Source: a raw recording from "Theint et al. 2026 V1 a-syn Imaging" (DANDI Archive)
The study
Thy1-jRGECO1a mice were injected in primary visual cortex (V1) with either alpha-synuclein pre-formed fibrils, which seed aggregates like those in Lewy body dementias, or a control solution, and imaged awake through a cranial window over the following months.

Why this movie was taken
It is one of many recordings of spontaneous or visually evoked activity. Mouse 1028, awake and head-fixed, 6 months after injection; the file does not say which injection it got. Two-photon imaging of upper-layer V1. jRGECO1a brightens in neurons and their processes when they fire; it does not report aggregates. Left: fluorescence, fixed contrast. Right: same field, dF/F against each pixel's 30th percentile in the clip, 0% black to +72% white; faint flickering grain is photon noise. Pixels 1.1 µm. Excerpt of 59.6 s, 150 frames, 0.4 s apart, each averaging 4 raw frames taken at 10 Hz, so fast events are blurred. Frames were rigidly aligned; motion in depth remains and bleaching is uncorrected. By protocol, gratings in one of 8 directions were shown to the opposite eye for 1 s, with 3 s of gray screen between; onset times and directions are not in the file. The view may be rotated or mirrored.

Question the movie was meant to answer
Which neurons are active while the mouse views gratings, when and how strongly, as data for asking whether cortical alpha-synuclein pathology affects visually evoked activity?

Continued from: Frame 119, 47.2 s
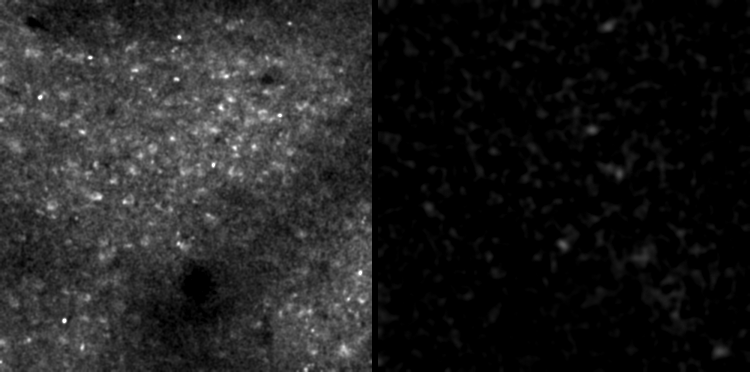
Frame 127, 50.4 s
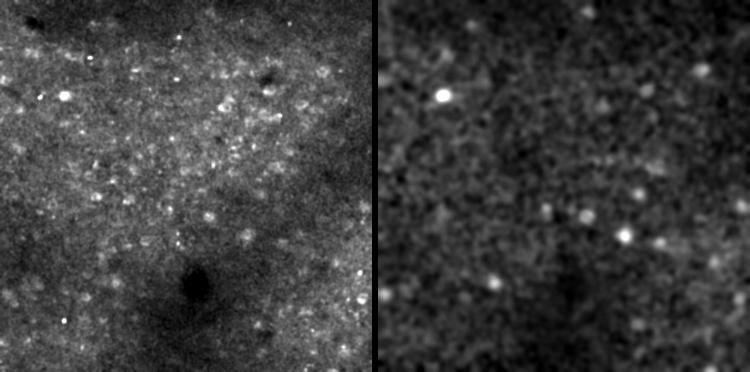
The network moves from a single firing neuron to a broad, spatially scattered ensemble. A central cell saturates dF/F at 47.6 s with only weak neighbours, falls to about a third at 48.0 s, nearly saturates again at 48.4 s, and is gone by 48.8 s, while tissue stays near baseline. This looks like two separate bursts; each drop is about as fast as jRGECO1a decay in Thy1 mice allows (PMC6181368).

The next event builds unevenly. The two sites that dominate at 50.4 s, one toward the field's edge and one near the vessel, are already weakly raised at 49.2 and 50.0 s, which suggests sparse early spiking before a stronger burst. A third cell climbs steadily from 49.2 to 50.0 s and then holds while its neighbour overtakes it, so recruitment is again staggered.

At 50.4 s several moderate cells join and the tissue signal jumps from about 2% to 13%, least around the vessel, as expected if shared input fills fine processes with calcium. Steady bright points do not brighten with it, so depth motion is unlikely to be the main cause. A grating or spontaneous activity could be responsible.

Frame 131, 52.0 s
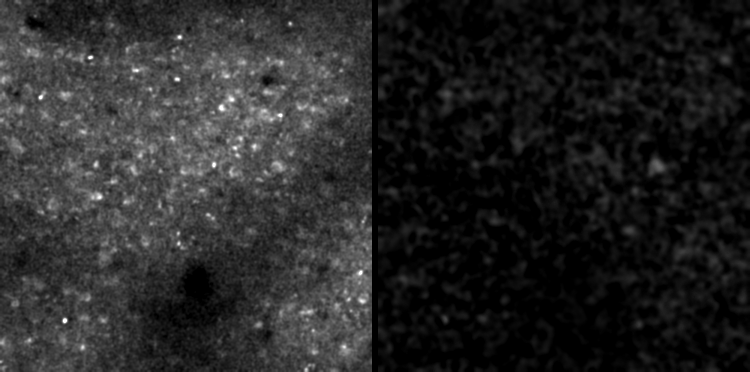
The population event of 50.4 s breaks up over 1.6 s as activity passes to other structures, ending in near-silence. By 50.8 s the edge cell has begun to dim and the strong cell near the vessel has lost over half its signal, while a site in the cell-rich region, only moderate before, becomes clear. The tissue at the far edge, across the dark band beside the vessel, also brightens as a patch, then fades over the next samples. Calcium in local processes probably causes this, as nearby input to one patch of dendrites and axons would, but a tilt of the imaging plane cannot be ruled out.

At 51.6 s a branched process appears near that cell-rich site, extending several soma widths. It is probably dendrites carrying calcium from back-propagating spikes or local input. By 52.0 s only a weak remnant remains there.

The edge cell falls to a weak signal at 51.2 s, returns strongly at 51.6 s and is almost gone at 52.0 s. With an indicator that halves in under 0.2 s in Thy1 mice (PMC6181368), this fits two short bursts about a second apart.

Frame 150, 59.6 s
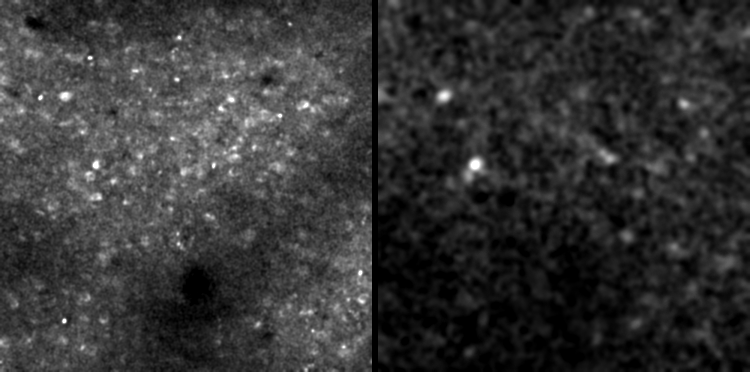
The network stays sparse until 53.6 s, then passes through three bouts of firing as the clip ends. One cell near the field's edge is strong at 54.0 s. By 54.8 s about twenty sites are raised, including a strong edge cell, a cell in the cell-rich region and a cluster near the far edge. The cell-rich neuron holds its signal to 55.6 s, so it probably kept spiking, and two edge-side neurons are active at 56.0 s. Activity is then isolated and mostly weak from 56.4 to 57.6 s.

At 58.0 s one neuron saturates strongly while three that have fired before reach moderate levels; nearly all fade by 58.4 s. At 58.8 s a different cell near the opposite corner saturates in otherwise dark tissue. At 59.6 s two neurons dominate together. The same two were active together at 56.0 s and, moderately, at 58.0 s, and fell quiet between bouts. Such repeated pairing could reflect shared input or similar tuning.

The onsets at 54.8 and 58.0 s follow the 50.4 s event by 4.4 and 3.2 s, near the grating cycle, whereas those at 58.8 and 59.6 s do not fit it. Tissue signal also rises at 59.6 s, least around the vessel, probably from calcium in fine processes.

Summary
Excitatory neurons in V1 carry jRGECO1a, which brightens when spikes admit calcium and fades as calcium is cleared. Small, changing sets of probable neurons fire in brief, staggered episodes that alternate with near-silence, as expected if shared input meets inhibition and differing tuning. Neither was measured here.

Broader events fall near 2.8, 7.2, 10.8, 14.4–15.2, 18.4, 26.0, 30.0, 34.8, 38.0, 46.0, 50.4, 54.8 and 58.0 s. The field and the number of active sites therefore wax and wane about every 4 s, with little response near 22 and 42 s. Signal between cells usually rises too, by up to about 16%, probably from calcium in fine processes. Single cells also saturate alone, at 12.8, 40.0, 47.6 and 58.8 s, and other activity falls between the main events.

Steady bright points and vessel outlines barely change as the tissue brightens, so depth motion probably contributes little. Fast collapses, as at 44.4 s, fit jRGECO1a's decay in Thy1 mice, which halves in about 0.11–0.18 s (PMC6181368). No steady gain or loss of activity is evident.

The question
The movie answers this partly. It shows which probable neurons become active, roughly when, and their relative dF/F: many scattered cells at 10.8 s, almost none at 34.4 s, two strong ones at 59.6 s. The roughly 4 s rhythm matches the grating cycle and is absent from a recording of the same field in this mouse facing a black screen, so gratings probably drive part of the activity. It is not proof: a second grating recording from this mouse shows no such rhythm, and off-cycle firing is common. Saturated display and 0.4 s averaging limit strength and timing. Without onsets and directions, tuning cannot be measured and single responses cannot be separated from spontaneous activity. The unknown injection and lack of known controls mean it says nothing about pathology's effect.

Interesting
First, one neuron recurs: the strongest cell at 0.0 s saturates at 2.0–2.4, 7.6–8.0, 11.2–11.6 and 59.6 s and is strong at 34.8 s. Two others often join it, as at 3.2 and 34.8 s. It could be highly excitable, broadly tuned or driven by a repeated stimulus. Recurrence is certain, its cause is not. Longer recordings with grating labels and dark periods would test this.

Second, cell firing and tissue signal partly separate: cells saturate amid nearly dark tissue at 12.8, 40.0, 47.6 and 58.8 s, whereas other events raise the whole field. Isolated firing may be spontaneous and field-wide rises driven by shared input. Confidence is moderate; grating times with pupil and locomotion tracking could test it.

Third, several small, intense points persist from 0.0 to 59.6 s without matching activity. They are probably jRGECO1a trapped in lysosomes, known in these mice (PMC6181368), though lipofuscin is possible. Persistence is clear, identity is a guess. Spectral imaging and matched histology for lysosomes and phosphorylated alpha-synuclein could identify them.

